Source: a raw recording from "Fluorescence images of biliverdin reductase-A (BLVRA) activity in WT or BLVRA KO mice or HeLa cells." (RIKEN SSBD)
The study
The authors image NIR-GECO1, a near-infrared calcium indicator that needs biliverdin as its chromophore, in SV40 large T-immortalised mouse embryonic fibroblasts from wild-type or Blvra-/- mice. Biliverdin reductase-A converts biliverdin to bilirubin. Cells were imaged before and after 1 µM ionomycin, a calcium ionophore, in two independent experiments; wild-type controls also received it.

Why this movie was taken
It is one of several recordings in this set, here of Blvra-/- cells expressing NIR-GECO1-P2A-EGFP. Two panels show one field. Left, grey: NIR-GECO1 (635 nm excitation), an inverse indicator that dims when calcium rises; weak signal may include autofluorescence. Right, green: free EGFP (488 nm), an expression reference, not a calcium sensor. Single confocal plane, 20x, 1.242 µm/pixel, 40 unevenly spaced frames, 0 to 1046 s. Ionomycin treatment is inferred, with addition between the third and fourth frames (52-79 s), where the field jumped 80 µm; the jump was corrected by translation and cropping, but focus may also have shifted. Lightly smoothed, fixed contrast per channel, gamma 0.7, no bleach correction; brightness cannot be compared between panels or movies.

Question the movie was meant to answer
Does NIR-GECO1 signal in Blvra-/- fibroblasts change after ionomycin, and if so when and in which cells, relative to EGFP?

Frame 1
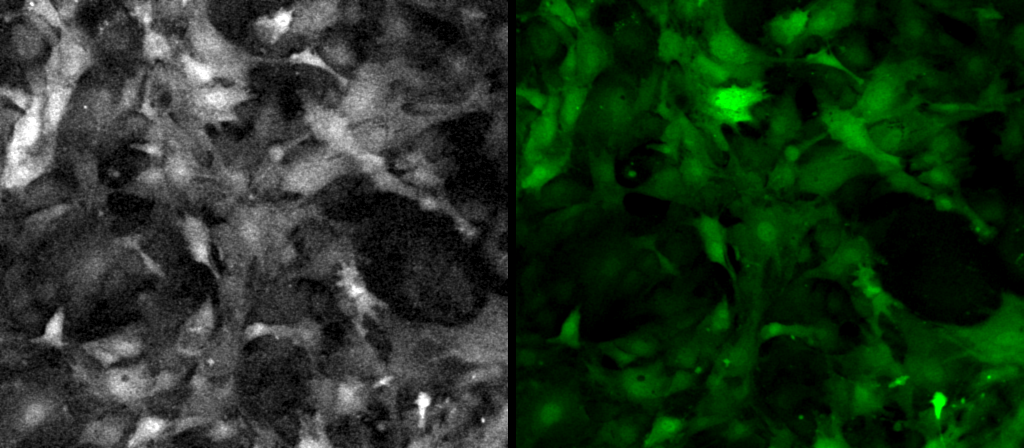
These immortalised Blvra-/- fibroblasts are at rest before ionomycin, and most EGFP-expressing cells also give a clear NIR-GECO1 signal, consistent with low cytosolic calcium and enough biliverdin to make the sensor fluoresce. Heme oxygenase makes biliverdin from heme, and biliverdin reductase-A normally reduces it to bilirubin. Without that enzyme, biliverdin probably accumulates and fills more of the sensor, although this field alone, with no wild-type comparison, cannot show that.

The fibroblasts form a crowded, overlapping layer of broad, flat cells and narrow spindles with long processes, and poorly expressing cells or gaps leave dark areas between them. NIR-GECO1 and EGFP come from one transcript, so they broadly mark the same cells, but not in fixed proportion: the spiky-edged cell that far outshines its neighbours in EGFP stands out much less in NIR-GECO1, while some elongated cells show the reverse. Differences in chromophore loading, resting calcium, protein turnover or autofluorescence could explain this.

Fibroblasts keep cytosolic calcium near 100 nM by pumping it out and into the ER. Ionomycin should carry calcium across membranes and overwhelm those pumps; calcium-bound NIR-GECO1 should then dim while EGFP stays comparatively steady. A single frame cannot reveal spontaneous calcium activity.

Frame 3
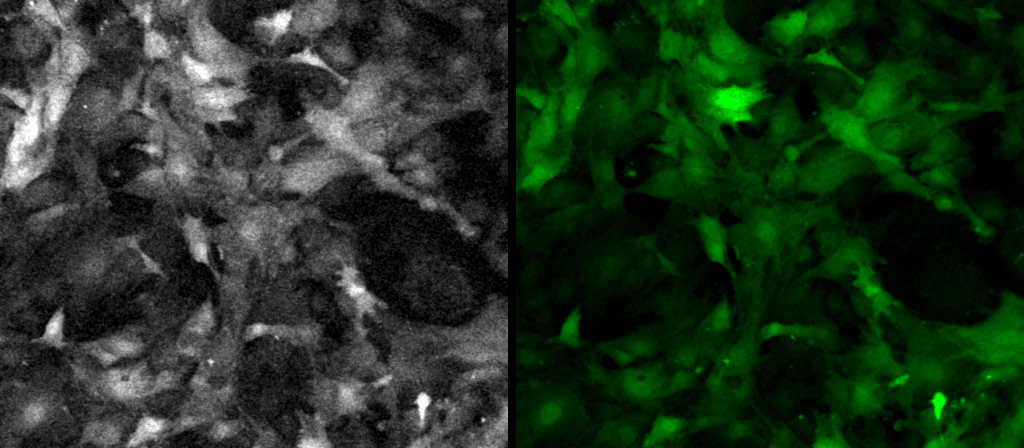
The fibroblasts hold steady over these 54 s, before the inferred ionomycin addition. NIR-GECO1 and EGFP keep nearly the same cell-to-cell pattern, and no cell shows a sustained NIR-GECO1 dimming beyond the grain between frames. Cytosolic calcium therefore probably stays near its resting level, with pumps balancing the slow leak from the ER and across the plasma membrane. Brief spikes between frames about 27 s apart could have been missed, as could changes too small for this noisy signal.

The persistent mismatch between the two reporters makes a passing calcium transient at the first frame an unlikely explanation for it. Stable differences in chromophore loading, protein turnover, autofluorescence or resting calcium remain possible. The cells also keep their outlines and processes, and neither reporter fades obviously, so bleaching appears slight over these three exposures. This gives a short but usable baseline for judging the response to ionomycin.

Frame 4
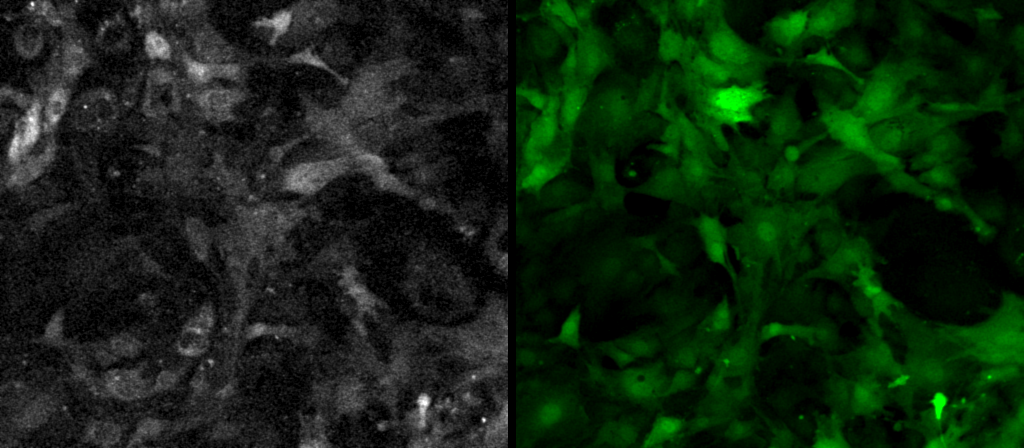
Cytosolic calcium probably rises across virtually the whole fibroblast layer within this 26 s interval. NIR-GECO1 falls by about 60% in a typical cell while EGFP keeps its pattern and brightness, which argues against cell loss or a focus shift as the main cause; the earlier steady baseline makes bleaching unlikely. The timing fits ionomycin, which typically empties the ER and lets external calcium in, though NIR-GECO1 cannot tell these sources apart.

The response is uneven in depth. Many broad cells fade almost into the background. The bright spindle among the elongated cells at the upper left still outshines its neighbours, but mainly because it started brightest: it too loses about 45%. The small round cell beside that group loses only about a quarter, and the tapered cell right of centre loses about a quarter from its cytoplasm. These cells may have received ionophore later, cleared calcium better, or carry more signal that calcium cannot quench.

Several dimmed cells now show a dark nucleus inside a brighter, partly speckled rim. Calcium probably reached nuclear sensor too, through the nuclear pores; the leftover rim could be less responsive sensor or autofluorescence from perinuclear organelles.

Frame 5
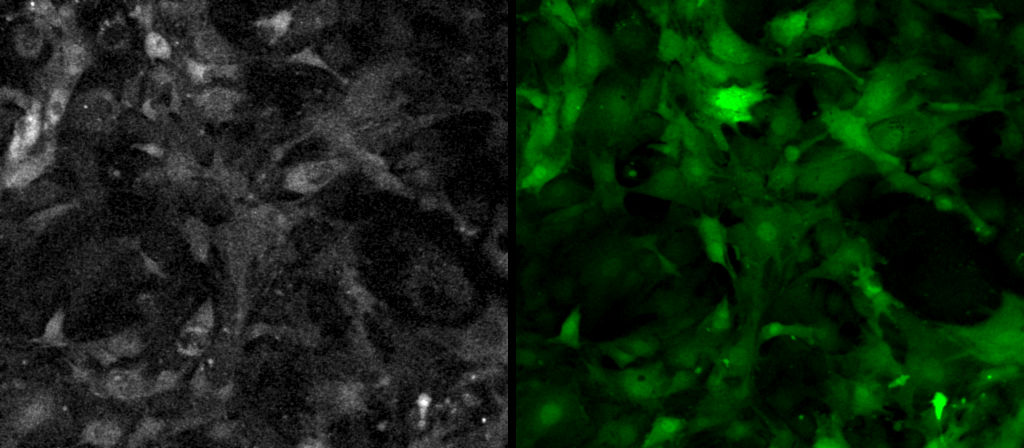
The calcium response now splits across the fibroblast layer: some cells begin to recover while in others the rise is still deepening. In the left and lower-left part of the field, two small spindles, a triangular cell, the broad cell left of centre and several neighbours partly regain NIR-GECO1 signal; the triangular cell climbs from about a quarter to 40% of its starting level. Their EGFP stays steady, so cytosolic calcium is probably falling from its peak rather than the cells moving or refocusing. Plasma-membrane pumps, with possible help from mitochondrial uptake and reuptake into the ER, could pull calcium down as the first release is spent, even with ionomycin present.

Meanwhile, the tapered cell right of centre, which had only partly dimmed at 80 s, loses more signal. Its nucleus falls to about 30% of the starting level while its cytoplasm keeps about 60%, so a dark nucleus now sits inside a brighter rim. The branched cell below it and a short process-bearing cell in the lower centre also fade further, to about a quarter of their starting signal. This favours a slower calcium rise in these cells, perhaps from slower ionophore delivery or stronger early clearance. The bright upper-left spindle neither recovers nor dims further, holding a little over half its starting signal.

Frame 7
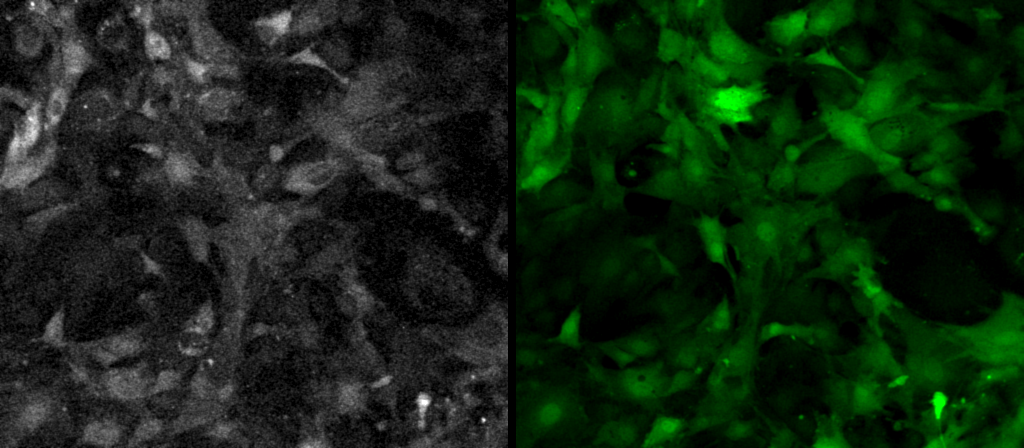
Cytosolic calcium is probably falling in a growing subset of fibroblasts, each on its own schedule, while others stay elevated. Left of centre, the broad cell that began to recover at 107 s regains NIR-GECO1 signal in its rounded middle to nearly 60% of the starting level by 134 s and keeps it at 161 s. The small round, knob-like cell beside the tapered one brightens over two frames, from about 30% to 65%, and several lower-left cells fill in from a patchy rim to a more even signal. EGFP changes little in these cells, which favours calcium leaving the sensor over new protein or a focus shift.

Pumps at the plasma membrane probably now outpace the ionophore-driven leak in these cells, perhaps because ER stores are largely spent. Recovery also shows that much of the earlier dimming was reversible, not sensor destruction.

The tapered cell still has a dark nucleus inside a brighter rim, and the short process-bearing cell in the lower centre remains dim despite strong EGFP. Calcium probably stays high there. The upper-left spindle remains at just over half its starting signal without recovering, so its brightness should not be read as a missing response.

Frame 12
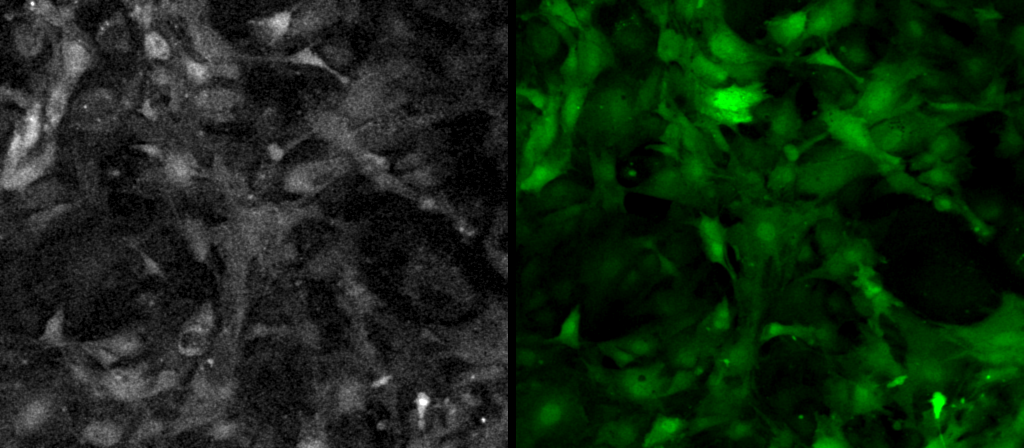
The fibroblast layer settles into a slower phase, in which some cells keep clearing calcium gradually while the late-deepening ones do not recover. The large pale cell in the lower left climbs from about 44% to 55% of its starting NIR-GECO1 signal and the knob-like cell beside the tapered one reaches about 70%, both without a matching rise in EGFP, so pumps are probably still gaining on the ionophore leak there. The layer as a whole gains only a few percent, so extrusion and leak may be nearing balance; a plateau does not prove full return to resting calcium.

The tapered cell right of centre keeps its dark nucleus. Nuclear NIR-GECO1 stays near a quarter of its starting level while the cytoplasm stays above half, and EGFP is even across both, so the nucleus has not lost protein or left the focal plane. Calcium probably stays bound to nuclear sensor, while part of the cytoplasmic signal may be less responsive. The short process-bearing cell in the lower centre likewise stays at about a quarter of its starting signal.

The upper-left spindle remains unrecovered at just over half. The rounded, rimmed profile in the lower left keeps a dark centre that was already there before the dimming, and EGFP is weak there, so a vacuole, a poorly expressing nucleus or an autofluorescent rim are all possible.

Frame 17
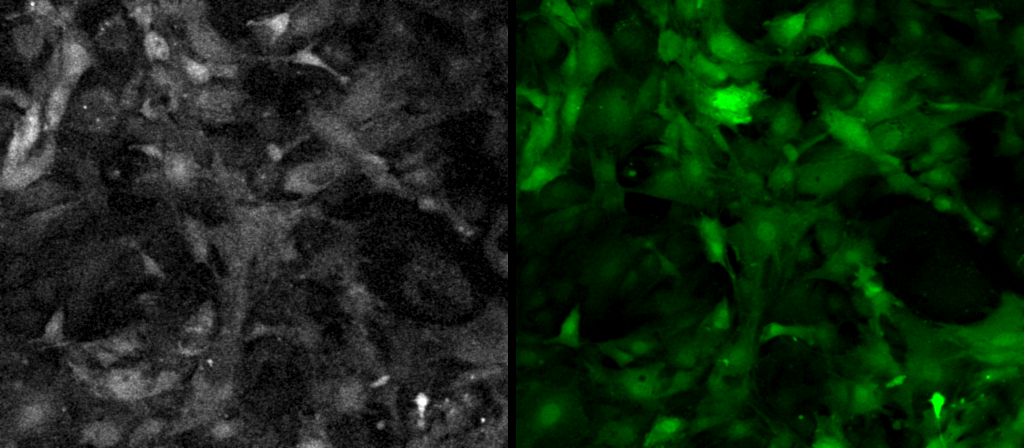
Most fibroblasts change little over these 134 s, with steady EGFP, although some still recover slowly. A narrow cell beside the upper-left spindle rises from about 37% to 45% of its starting NIR-GECO1 signal, and the large pale cell in the lower left reaches about 64%, while the layer as a whole gains only a few percent. Pump extrusion probably just outpaces the remaining ionophore leak in those cells and balances it elsewhere, although the plateau could lie above resting calcium. The absence of a layer-wide decline also argues against strong bleaching. The upper-left spindle stays at just over half its starting signal, and the short process-bearing cell in the lower centre remains faint despite its strong EGFP.

The tapered cell right of centre still carries a dark nucleus inside a brighter cytoplasm, with no sign of nuclear recovery. The rounded, rimmed profile in the lower left also keeps its dark centre through 429 s, varying only within the grain. Neither gives evidence for a late calcium fall, and the weak EGFP of the rounded profile makes it a poor place to read calcium.

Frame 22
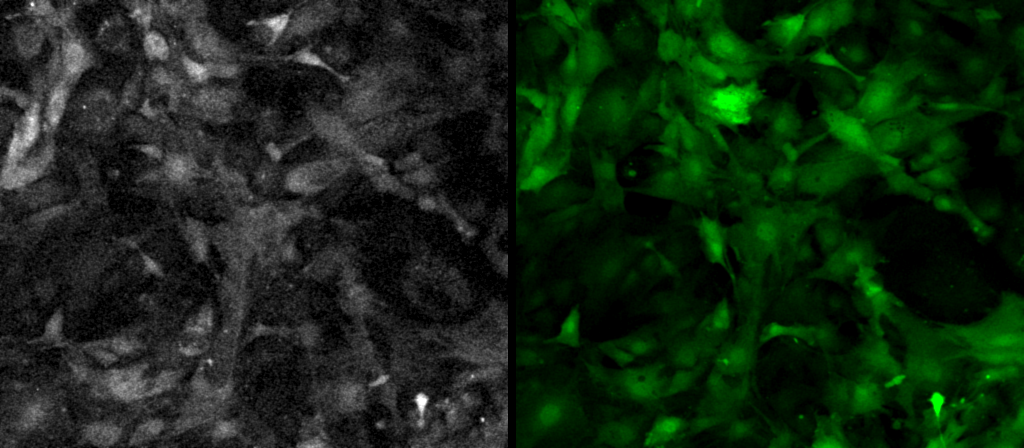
Most fibroblasts stay on the plateau for another 134 s. NIR-GECO1 varies little beyond the grain and EGFP keeps its pattern, so calcium extrusion and the remaining ionophore leak probably stay close to balance. The broad cell left of centre holds its recovered signal in the rounded middle, and the narrow cell beside the upper-left spindle still creeps upward, to about half its starting level. The tapered cell right of centre keeps its dark nucleus, at little more than a quarter of the starting signal, so nuclear sensor there has not been released. None shows a second sustained calcium rise, although spikes shorter than the roughly 27 s between frames could be missed. The upper-left spindle stays unrecovered, and the short process-bearing cell in the lower centre remains faint despite strong EGFP.

Cell shape begins to change in two places. The knob-like cell beside the tapered one becomes two-lobed and loses some of its regained NIR-GECO1 signal along with a little EGFP, so part of that loss is probably a change of form rather than calcium. The spiky margin of the brightest EGFP cell also starts to draw back by about two micrometres. Slow edge retraction fits both, and the rest of the layer stays in place and in focus. The rounded profile in the lower left keeps its rim and dark interior.

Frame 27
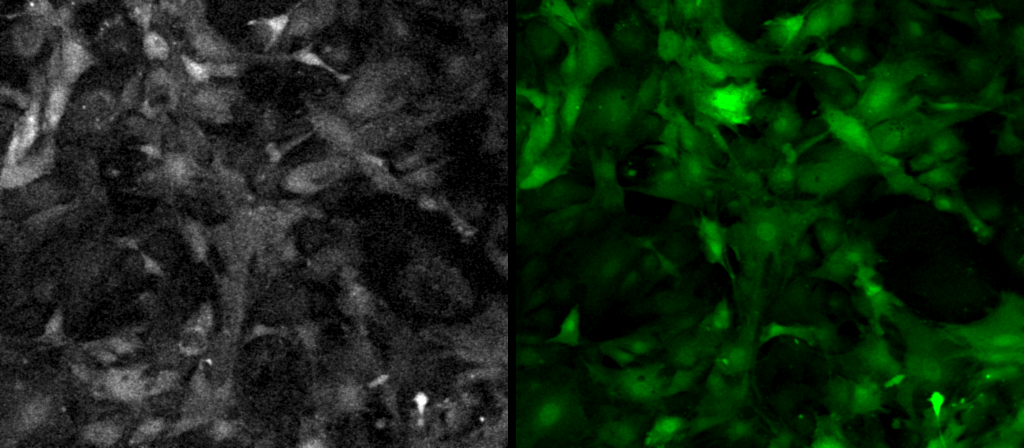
Most fibroblasts remain on the plateau through 697 s, about ten minutes after the inferred ionomycin addition. NIR-GECO1 varies little beyond the grain and EGFP keeps its pattern, so extrusion probably still matches the ionophore leak. The broad cell left of centre holds its recovered signal, the upper-left spindle stays at just over half its starting level, and the tapered cell keeps its dark nucleus.

A cell at the lower edge of the field, left of centre, begins to leave its plateau. It had stayed near a quarter of its starting NIR-GECO1 signal since the addition, and now creeps up from about 28% to 33% with constant EGFP. Calcium is probably starting to fall there many minutes after its neighbours, though the change is still small. The knob-like cell keeps shrinking in both reporters, which points to form more than calcium, and the spiky margin of the brightest EGFP cell retracts a little further.

At the right, a large cell with almost no EGFP still gives a faint, patchy NIR signal around its middle, at nearly the same level above its surroundings as before ionomycin. With so little reporter expressed and no dimming, this is probably largely autofluorescence, perhaps from perinuclear organelles. Similarly weak signal in dim cells therefore cannot be read as calcium alone.

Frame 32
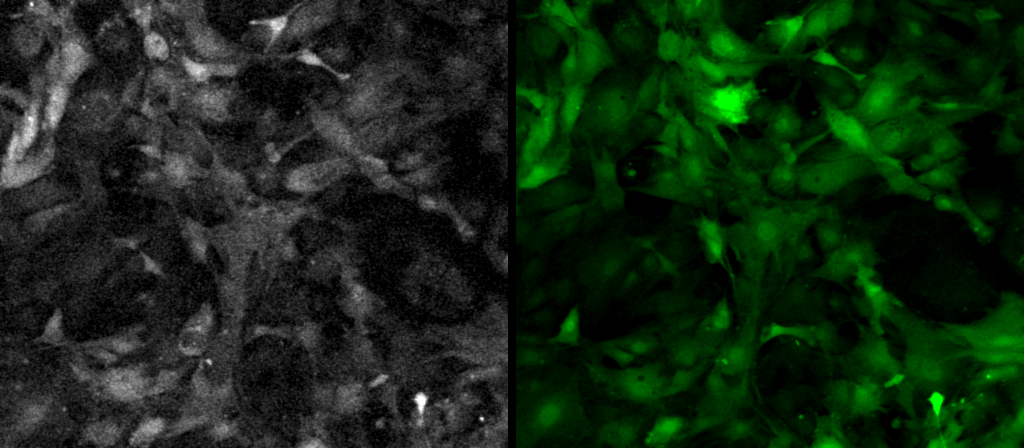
One fibroblast now clears its calcium long after its neighbours, while most of the layer stays on the plateau from 697 to 831 s. The cell at the lower edge of the field, left of centre, rises from about a third to half of its starting NIR-GECO1 signal with unchanged EGFP, so calcium is probably leaving its sensor rather than the cell thickening or moving into focus. Its pumps may only now be gaining on the ionophore leak, perhaps as ionophore or stored calcium runs down. The delay shows that a long, flat, dim phase need not mean lost sensor.

Elsewhere NIR-GECO1 changes little and EGFP keeps its pattern, with no second layer-wide rise. The broad cell left of centre keeps most of its recovered signal and the upper-left spindle is steady. This persistence argues against progressive loss of calcium control or membrane rupture, which would be expected to release free EGFP. The tapered cell right of centre keeps its dark nucleus, and the small round cell near the upper left stays evenly filled.

The rounded lower-left profile still has a rim and dark interior, so its identity remains uncertain. The large right-hand cell with almost no EGFP keeps its patchy NIR signal, as autofluorescence would.

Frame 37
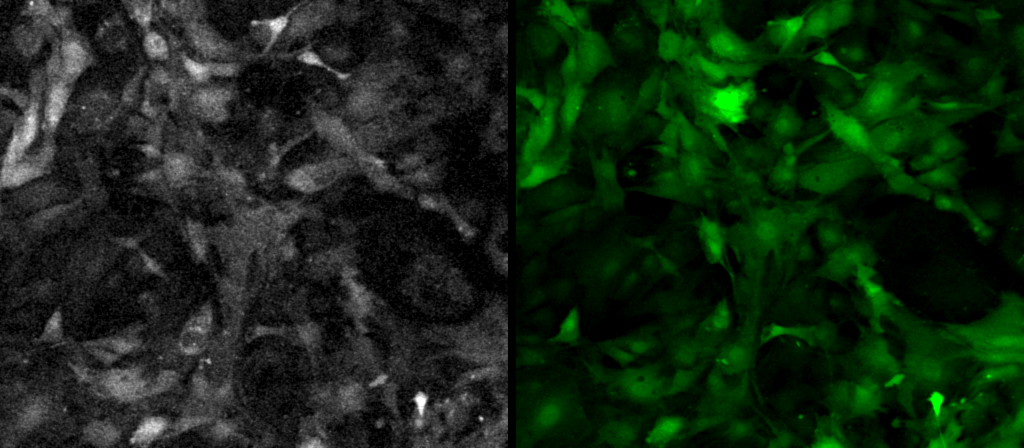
The late-clearing fibroblast at the lower edge of the field now makes most of its recovery. Its NIR-GECO1 climbs from about half to three quarters of the starting signal by 966 s, roughly 15 minutes after the inferred ionomycin addition, while its EGFP stays constant. Calcium is probably falling fast there compared with the slow drift in other cells. The size of this return also shows that bleaching and chromophore loss cannot account for most of the earlier dimming in this cell.

Most other fibroblasts remain on the plateau, so extrusion and leak probably stay near balance. The broad cell left of centre holds most of its recovered middle and the upper-left spindle stays at just over half its starting level. The tapered cell right of centre keeps a dark nucleus at about a third of its starting signal, with the cytoplasm near two thirds.

The knob-like cell beside the tapered one becomes thinner and less compact, with both reporters weaker than early in the response, so its NIR-GECO1 loss should not be read as calcium alone. The brightest EGFP cell continues to draw in its spiky margin. Slow cytoskeletal remodelling could explain both. The rounded lower-left profile keeps its rim and dark interior.

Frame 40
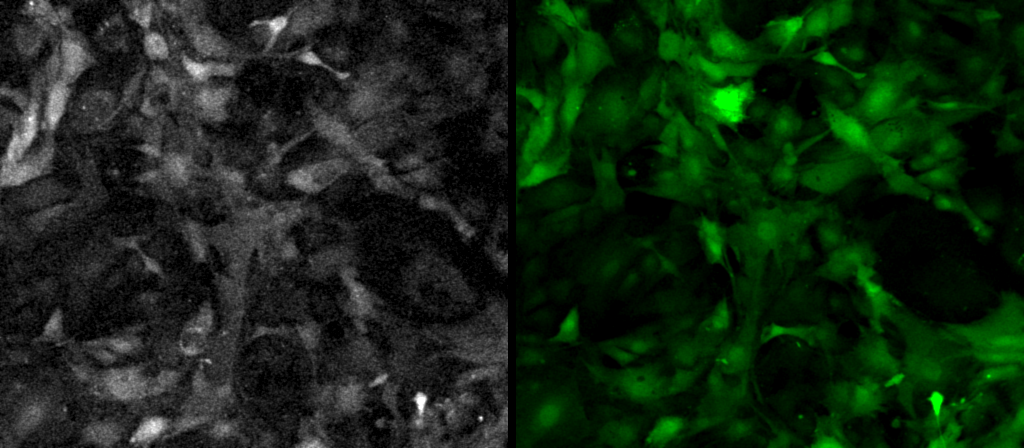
The fibroblasts end the recording mostly on their plateau, with no new calcium rise in the last 80 s. The late-clearing cell at the lower edge levels off near 80% of its starting NIR-GECO1 signal, and EGFP keeps its pattern. The tapered cell right of centre still has a dark nucleus, the upper-left spindle stays at just over half its starting level, and the knob-like cell beside the tapered one keeps its thinned form and process. The rounded lower-left profile still has a rim and a darker interior, so its identity stays unresolved.

Over the whole movie, NIR-GECO1 dims in essentially all Blvra-/- cells by 80 s, deepens in a few by 107 s, then recovers to varying degrees: quickly in some cells, after ten minutes in one, and hardly at all in others, without matching EGFP changes. A typical cell ends near half its starting signal. A calcium rise followed by extrusion explains this best, and shows that the sensor works reversibly in these cells. Recovery to true resting calcium is unproven, and without wild-type cells or a vehicle control, this field cannot show what losing biliverdin reductase-A contributes or fully exclude a disturbance from the addition itself.

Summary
Fibroblasts keep cytosolic calcium low by pumping it out and into the ER. NIR-GECO1 dims when it binds calcium, while EGFP follows expression. Cells hold a steady NIR-GECO1 signal from 0 to 54 s. By 80 s, just after the inferred ionomycin addition, the sensor loses about 60% of its signal in a typical cell while EGFP keeps its pattern, so calcium probably rises across the layer. A tapered cell right of centre dims only partly by 80 s and further by 107 s, with a dark nucleus that suggests calcium reached nuclear sensor too; this nucleus stays dark to the end. From 107 s some cells brighten again, where pumps probably outpace the ionophore leak. Most then sit on a slowly rising plateau to 1046 s, ending near half their starting signal. One cell at the lower edge stays dim for about ten minutes and then recovers to about 80%. Residual calcium best explains the shortfall elsewhere, though altered sensor loading is possible. EGFP retention argues against widespread membrane rupture.

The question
The movie answers it partly. NIR-GECO1 does change: essentially all Blvra-/- fibroblasts dim between 54 and 80 s, and the tapered, branched and short process-bearing cells dim further by 107 s. The upper-left spindle loses about 45% and does not recover. Recovery begins in some cells at 107 s, spreads by 161 s, and slows after about 295 s, with the lower-edge cell recovering mainly from 697 to 966 s; the short process-bearing cell stays near a quarter. EGFP shows no matching loss and recovery, which favours calcium over expression, bleaching or focus. In the sister recordings, two Blvra-/- fields also dim and partly recover, while two wild-type fields dim, stay dim and contain many cells that retract and round up. The wild-type cells are sparser and one field loses focus at the addition, so this contrast cannot be assigned to biliverdin reductase-A. The treatment time is inferred and there is no vehicle control.

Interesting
1. Cells recover on very different schedules, from under a minute after the addition to more than ten minutes in the lower-edge cell, and the upper-left spindle does not recover at all. Ionophore delivery, pump capacity or calcium-insensitive signal may differ. The timing differences are secure, their cause is not. Faster imaging with a second calcium dye, with and without external calcium or ER pump inhibition, would help.

2. The tapered cell's nucleus falls to about 30% of its starting signal by 107 s and stays near there, while its cytoplasm keeps about 60% and EGFP is even across both. Nuclear pores should let calcium equalise, so a less responsive cytoplasmic sensor pool, autofluorescent organelles or an overlapping cell may contribute (moderate confidence). A nucleus-targeted sensor and cells without sensor would test this.

3. The brightest EGFP cell draws its spiky margin back by about 13 µm, mostly after 429 s, while the surrounding layer stays in focus. Calcium-driven actomyosin contraction is possible, but ordinary edge remodelling could do it (low confidence). Z-stacks with a membrane marker, a vehicle control and myosin inhibition would separate these.

